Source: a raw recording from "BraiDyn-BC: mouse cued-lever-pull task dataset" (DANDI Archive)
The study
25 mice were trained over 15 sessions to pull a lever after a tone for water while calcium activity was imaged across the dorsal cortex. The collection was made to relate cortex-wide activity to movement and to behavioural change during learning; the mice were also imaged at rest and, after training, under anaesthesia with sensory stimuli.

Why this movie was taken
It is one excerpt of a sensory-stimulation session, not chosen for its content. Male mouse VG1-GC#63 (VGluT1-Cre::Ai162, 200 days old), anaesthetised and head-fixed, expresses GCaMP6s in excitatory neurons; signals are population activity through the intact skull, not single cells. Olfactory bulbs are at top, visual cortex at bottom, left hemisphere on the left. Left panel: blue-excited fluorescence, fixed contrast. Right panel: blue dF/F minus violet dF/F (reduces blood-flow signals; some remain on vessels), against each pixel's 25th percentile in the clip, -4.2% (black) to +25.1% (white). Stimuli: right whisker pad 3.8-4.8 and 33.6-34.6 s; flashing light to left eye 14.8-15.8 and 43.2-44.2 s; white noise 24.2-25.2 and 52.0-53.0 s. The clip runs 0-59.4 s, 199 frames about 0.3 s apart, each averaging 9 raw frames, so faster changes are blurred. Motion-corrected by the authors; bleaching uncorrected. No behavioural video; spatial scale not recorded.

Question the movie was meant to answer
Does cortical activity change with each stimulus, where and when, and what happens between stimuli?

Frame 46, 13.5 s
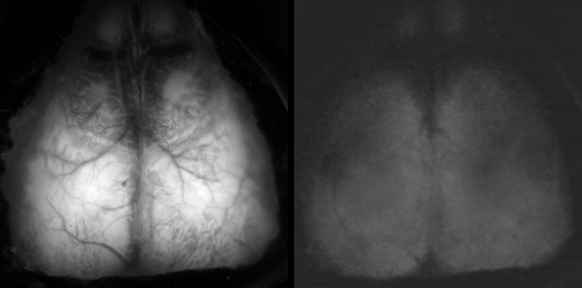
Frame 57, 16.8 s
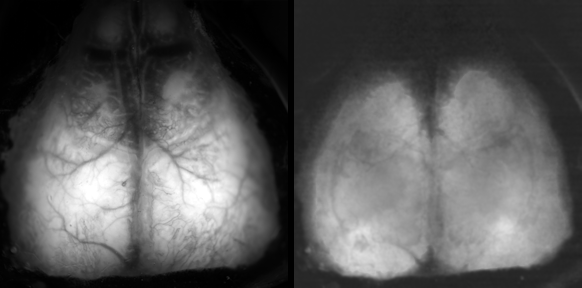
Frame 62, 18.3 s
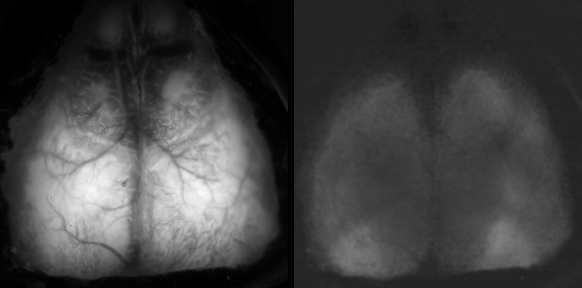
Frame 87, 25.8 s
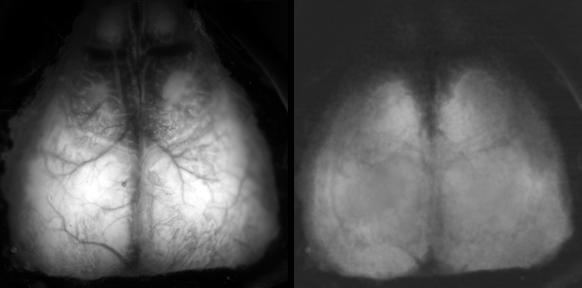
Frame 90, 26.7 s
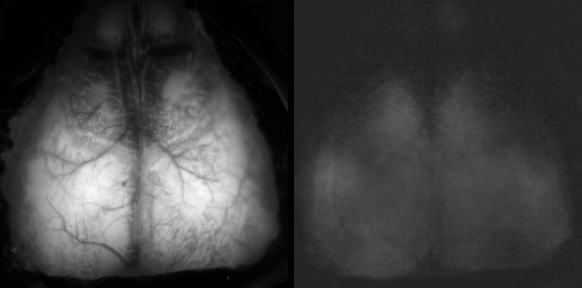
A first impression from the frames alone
The same parietal module can start a wave, be skipped by one, or outlast one. Seen: at 20.1 s two round, mirror-placed islands stay near silent while the cortex around them is active, with weaker islands at 28.8 and 59.4 s. At nearly the same place a patch lights up first at 37.2 s (earlier at 7.8 and 12.9 s, mainly left) and at 52.5 s, and the right one outlasts its neighbours at 32.1 s. So this is a fixed area whose excitability appears to change sign relative to its neighbours. Inference: it may follow its own recovery cycle, or its own thalamic drive, partly decoupled from the travelling front, so that waves flow around it when it is refractory and start from it when it is ready. The notes list these events separately; that they share a location is the new point.

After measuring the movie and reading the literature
A cortical patch leads or lags slow waves
In one minute of recording from an anaesthetised mouse, a small patch on each side of the cortex was ahead of some slow waves, behind others and active after some, but most cortical sites tested also did all three, and the time since the patch's own last activity did not predict its role.

Under anaesthesia this cortex alternates between quiet and active phases: 15 waves in 59 s. The reader proposed that one parietal patch can start a wave, be skipped by one or outlast one, because of its own recovery cycle or thalamic drive.

Two results go against this. First, the behaviour is common: 192 of 290 sites tested lead, lag and outlast at least one wave each. Second, the patch's history does not predict its role. Four waves arriving 2.9-3.1 s after its last right-side peak found it leading, lagging, leading and neutral; over 58 waves per side in four clips, time since activity gave rho -0.12 and -0.10. A weak effect could be missed. Thalamic drive cannot be tested.

What is seen is a real, compact, mirrored patch. After allowing for slow indicator decay, the right patch is the same place when it leads (37.2, 52.5, 53.1 s), fires alone (31.5-31.8 s) and forms a hole (19.8 s): footprints overlap 0.50-0.62 at three assumed decays. On the left the overlap is 0.35-0.45. Over 15 waves the right patch leads 4, lags 5 and outlasts 5; the left leads 6, lags 4 and outlasts 7. But a hole surrounded on all sides occurs in 1 of 15 waves, and it is a delay, not a skip: the patch catches up by 20.4 s and peaks at 9.7% against 10.7%.

Could processing make it? Nine-frame averaging blurs delays shorter than 0.3 s, and one decay constant for all areas could mimic outlasting. It would not explain a patch that also leads and lags. Blue-only fluorescence shows the same contrast (r 0.97 right, 0.80 left), and the key right-patch frames are unclipped. The violet channel was not available. Excerpts of one minute cannot give reliable rates.

Where the wave begins may explain part of it. With the patch region excluded, farther origins go with later recruitment on the right (rho -0.44, 62 waves) but not on the left (-0.09), and not significantly in the main clip. I hold this at 45%.

Leads and lags also occur in 3 of 3 other anaesthetised movies, lags rarely in two, and enclosed holes in 2 of 3; positions in the two other mice were chosen from the data. Limb or trunk identity rests on position alone.

The source passages read do not report it. The nearest opened paper, PMC8055070, already shows somatosensory cortex as a preferred source and as a bilateral source-or-sink mode. Only the single-patch description and the negative history test remain as new.

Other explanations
1. Generic behaviour of any site. For: 192 of 290 sites in main, 139 of 271 in other6, 179 of 304 in other2 and 99 of 253 in other3 show all three roles. Against: strength on the right is in the 99th percentile in main, though only 94th-95th in other6. Compatible with the best explanation; about 30% as the whole story.
2. Own recovery cycle. Against: waves 2.85, 3.04, 3.06 and 3.12 s after the last right-patch peak had onset contrasts +1.87, -2.80, +2.41 and -0.08 %/s. Pooled over 58 waves per side: rho -0.12 (p 0.38) and -0.10 (p 0.47) against time since activity; 0.11 and 0.16 against prior activity. For: main right patch falls after a late discharge (-0.49, p 0.08), but other6 gives +0.35. other6 onset against previous onset is -0.53, p 0.05, and other3 left against prior activity is +0.66, opposite to refractoriness; both uncorrected for many tests. About 8%.
3. Separate thalamic drive. Untested. Lone firing at 31.5 s fits it, but fits local cortical activity equally. About 10%.
4. Stimulus. The 52.5 s event falls in white noise, and other6 contrast rises after noise at 3.9 s, but not after other6 45.1, other2 22.6 or promptly at main 24.2 s. Possible for that event only.
5. Blood flow, display or deconvolution artefact. Blue-only agrees and results hold at three decay constants. About 4%.

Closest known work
Nearest: PMC8055070 (Liang et al. 2021; opened). Same: anaesthetised mouse, dorsal cortex, sources, sinks and saddles at preferred locations similar across mice; S1 a favoured source; mode 5 a sink, or source in the opposite direction, in somatosensory cortex of both hemispheres; S1 leads in one example and slows in another. Differs: voltage imaging, 0.5-4 Hz; the passages read do not follow one compact patch from wave to wave or show lone late firing. What is left as new is that descriptive detail and the negative history test.

PMC7835516 (opened): rat isoflurane; shifting foci, local-only waves, mirrored hemispheres; onset sites appeared unordered.
PMC5401891 (opened): conserved wave motifs with somatosensory and visual origins; no single-patch roles in the passages read.
PMC7026117 (opened): spontaneous limb and whisker motifs under isoflurane; no delayed recruitment in the passages read.
PMC10011502 (opened): propagation modes and models of mouse slow waves; no such patch in the passages read.
Kuroki 2018 and Pazienti 2022 (titles from reference lists) were not found by searches and not opened.

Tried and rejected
Half-rise lag: mostly below one frame, SD only 79th (R) and 76th (L) percentile of sites. Time since own peak, previous amplitude, previous late discharge, previous onset: none significant in main. Prior activity pooled: none significant. Remote wave origin: significant on the right when pooled, not on the left or in main. Stimulus locking: inconsistent. Uniqueness of three roles: rejected, 192 of 290 sites. Searches ran out.

